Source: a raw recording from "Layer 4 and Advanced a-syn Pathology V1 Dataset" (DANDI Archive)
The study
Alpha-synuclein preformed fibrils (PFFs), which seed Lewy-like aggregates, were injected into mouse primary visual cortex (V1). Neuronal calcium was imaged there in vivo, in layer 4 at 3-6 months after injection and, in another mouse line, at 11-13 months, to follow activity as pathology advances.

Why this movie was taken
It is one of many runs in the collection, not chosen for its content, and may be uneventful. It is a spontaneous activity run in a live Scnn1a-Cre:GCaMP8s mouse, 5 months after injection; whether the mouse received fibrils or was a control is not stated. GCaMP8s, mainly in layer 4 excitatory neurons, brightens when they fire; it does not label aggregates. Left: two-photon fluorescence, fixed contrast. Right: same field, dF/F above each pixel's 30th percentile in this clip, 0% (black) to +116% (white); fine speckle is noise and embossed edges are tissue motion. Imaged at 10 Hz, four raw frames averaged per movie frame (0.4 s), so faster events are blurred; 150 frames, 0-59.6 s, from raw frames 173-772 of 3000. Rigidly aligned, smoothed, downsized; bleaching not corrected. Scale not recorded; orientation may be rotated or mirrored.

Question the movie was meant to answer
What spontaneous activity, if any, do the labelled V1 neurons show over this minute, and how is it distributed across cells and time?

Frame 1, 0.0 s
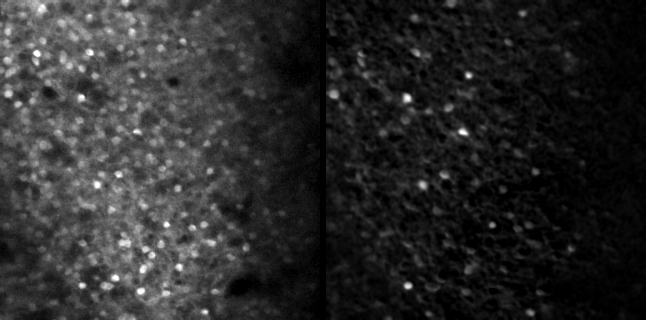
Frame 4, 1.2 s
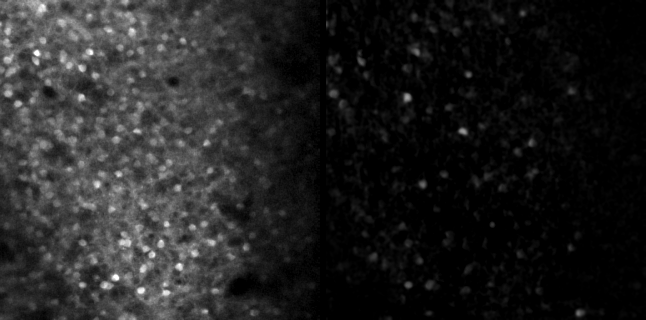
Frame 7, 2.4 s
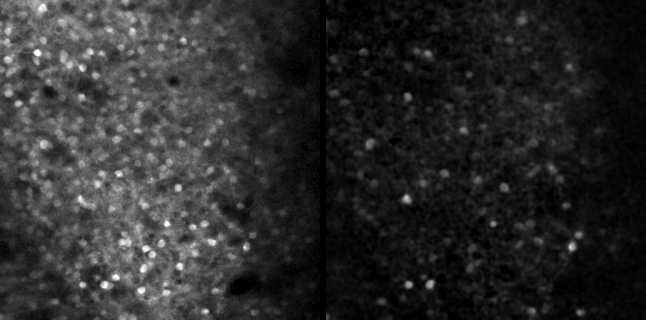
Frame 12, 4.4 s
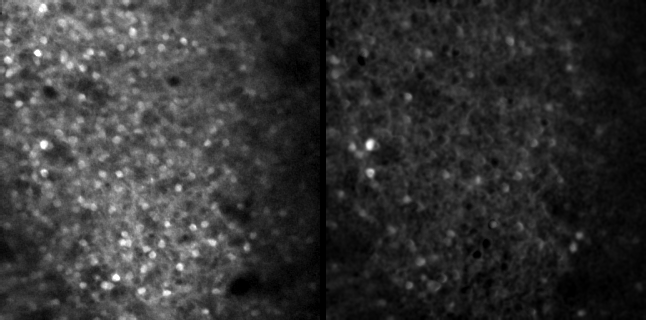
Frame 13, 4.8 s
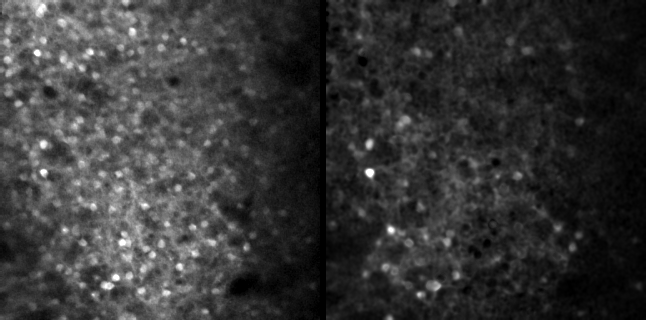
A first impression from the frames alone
The long-firing neuron was already raised at the start and then occupied a 'hole', so its active state may be longer and more recurrent than the one counted episode. Seen: a small soma at this position is moderately raised at 0-3.2 s. It becomes a dark-rimmed ring at 4.4-5.2 s and a below-baseline hole from about 10 to 20.4 s, while the plane is displaced. It reappears faintly at 22-23.6 s, climbs in stages from 25 s to the display maximum, holds to about 46 s, is absent at 50.8-54.4 s without forming a hole, and is bright again at 56-59.6 s. The earlier notes treat the hole and the neuron separately. Inference: the cell went unsampled for much of the first 20 s, so the onset near 26 s is only the first well-sampled onset. The late gap is the one convincing silence, because no hole forms there and neighbours stay visible. The cell may switch between a persistent firing state and silence. In cortex this can arise from persistent synaptic drive, intrinsic plateau mechanisms or altered calcium handling; treatment is unknown, so no link to synuclein is possible.

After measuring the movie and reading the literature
One cortical neuron brightens repeatedly within a minute
One labelled nerve cell in mouse visual cortex is bright three times in a minute, with one well-supported quiet gap and one earlier quiet spell partly blurred by focus drift, and the dark "hole" seen in its place is not evidence of a missed bright state.

Tests that could not be run come first. There is no z-stack or second colour channel, spike recording, behaviour, treatment label or unclipped trace. Focus is therefore only estimated from image structure, and cause is untested.

The observation is right for this one cell. It is bright at the start, dim by 6-8 s, below baseline inside a hole to about 20 s, bright from 21.6 to about 48 s, dim at 52.5-55.2 s and bright again. Three high epochs are counted, two cut by the clip ends. A constant centre supports one soma.

The first reader took the hole as a sign of an unsampled cell and its absence as proof of silence. That test fails: the core is 14% below its own 30th percentile in the hole and 12% below in the late gap. The hole stands out because neuropil around it is raised 16% in one period and not the other. A real plane shift adds to it, strongest at 11-16 s.

The late gap is nevertheless well supported, for another reason. All 8 of its frames have a plane-matched bright frame of the same cell in all four versions of the plane proxy, and 75 nearby ROIs change far less. The earlier quiet is less secure. At 18.4-21.2 s the soma is compact and dim, with 6, 6, 8 and 8 of 8 frames matched, which makes the onset at 21.6 s probably real. At 6-9 s only 1, 1, 7 and 8 of 8 are matched, so an episode running on into the blurred interval cannot be excluded.

Evidence against my reading: two drift components statistically fit 72% of this cell's variance, and the proxy nearest the cell moves during the late gap (0.29-0.38, against 0.16 at 56-59.6 s). Slow real activity can correlate with drift, and the jump at 55.2-56.8 s happens with little far-proxy change, but focus may shape part of the trace.

Persistent-state language goes too far. The plateau is clipped, the climb is graded, and the late fall (4.4 s) matches the clip's median of 4.8 s for 74 falls. Long epochs occur in 4 of 4 other movies by a threshold count, also after a drift screen; by a stricter measure they occur in 3 of 4, but in only 1 of 4 after the screen. The same cell was not found in the mouse's other two movies.

Slow rate changes of single cortical neurons are already documented. The record reports no analysis. In short: one recurrently active neuron, one convincing gap, and a hole made by display and focus.

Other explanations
1. Focus alone makes all three episodes (about 7%): 8 of 8 matched late-gap frames and 75 stable neighbours speak against it; the 72% drift fit and near-cell proxy speak for a contribution.
2. Cell stayed high through the hole, one episode to about 48 s (first reader; about 15%): low, compact soma at 18.4-21.2 s, with 6-8 of 8 frames plane-matched, is against. 6-9 s is matched in only 1 of 8 frames by far proxies, so that side is weak.
3. Two somata (about 3%): centroid constant in the main epochs; exact stacking not excluded.
4. Slow calcium clearance (about 10%): late 75-25% fall 4.4 s, against a median of 4.8 s for 74 falls in this clip, so not unusual; slower than the roughly 0.2 s jGCaMP8s half-decay in one reported test.
5. Intrinsic bistability or persistent drive (about 10%): graded 5.6 s climb argues against a clean switch; clipping and 0.4 s averaging prevent a bimodality test.
Processing: averaging 4 frames cannot create episodes of many seconds. Clipping can make the top look flat. The percentile baseline does create the hole's look. A one-minute excerpt cuts the first and last epochs.

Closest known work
Nearest opened: PMC6458908 (passages). Spikes in frontal cortex of head-fixed mice: single neurons' firing varies over tens of seconds to minutes, slow changes largely set by arousal. Same: slow, cell-specific rate changes. Differs: electrophysiology, frontal cortex. Left as new: only an example, by calcium imaging, in the layer 4-targeted line in V1.
PMC8643497 (passages): awake two-photon imaging 9 months after striatal fibrils, raised spontaneous activity in layer 2/3 somatosensory cortex. Differs in area, layer and measure; no long on-off episodes in the passages read.
PMC7318612 (passages): z-motion of microns alters V1 imaging signals, strongly for boutons, less for larger structures. Relevant to the hole.
PMC4689513 (passages): firing lasting seconds to minutes from slow sodium decay in olfactory mitral cells; a mechanism lead only.
PMC10060165 (passages): jGCaMP8 kinetics.
PMC5766587 (not opened; abstract): slow firing fluctuations in isolated mouse S1.

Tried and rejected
- Unsaturated edge pixels to read the plateau: one pixel passed, unusable.
- Finding the cell in the same mouse's other two movies by translation, rotation and mirror: none.
- Removing drift by regression: drift components fit 72% of the target. That screen would discard the target, and a slow real signal can also correlate with drift, so it is reported but not used to reject it.
- A single far plane proxy: replaced by four versions, which disagree for 6-9 s. Jackknife over 16 blocks: late gap 0.13, sd 0.14; 57.6-59.6 s 0.03, sd 0.13; so the proxy is coarse.
- My earlier statement that proxy-matched quiet exists at 6-6.8 s is withdrawn for the far proxies.
- A co-active partner among 108 ROIs: best correlation about 0.56.
- Lateral motion or repeated frames: shifts under about 0.7 px; no repeats.

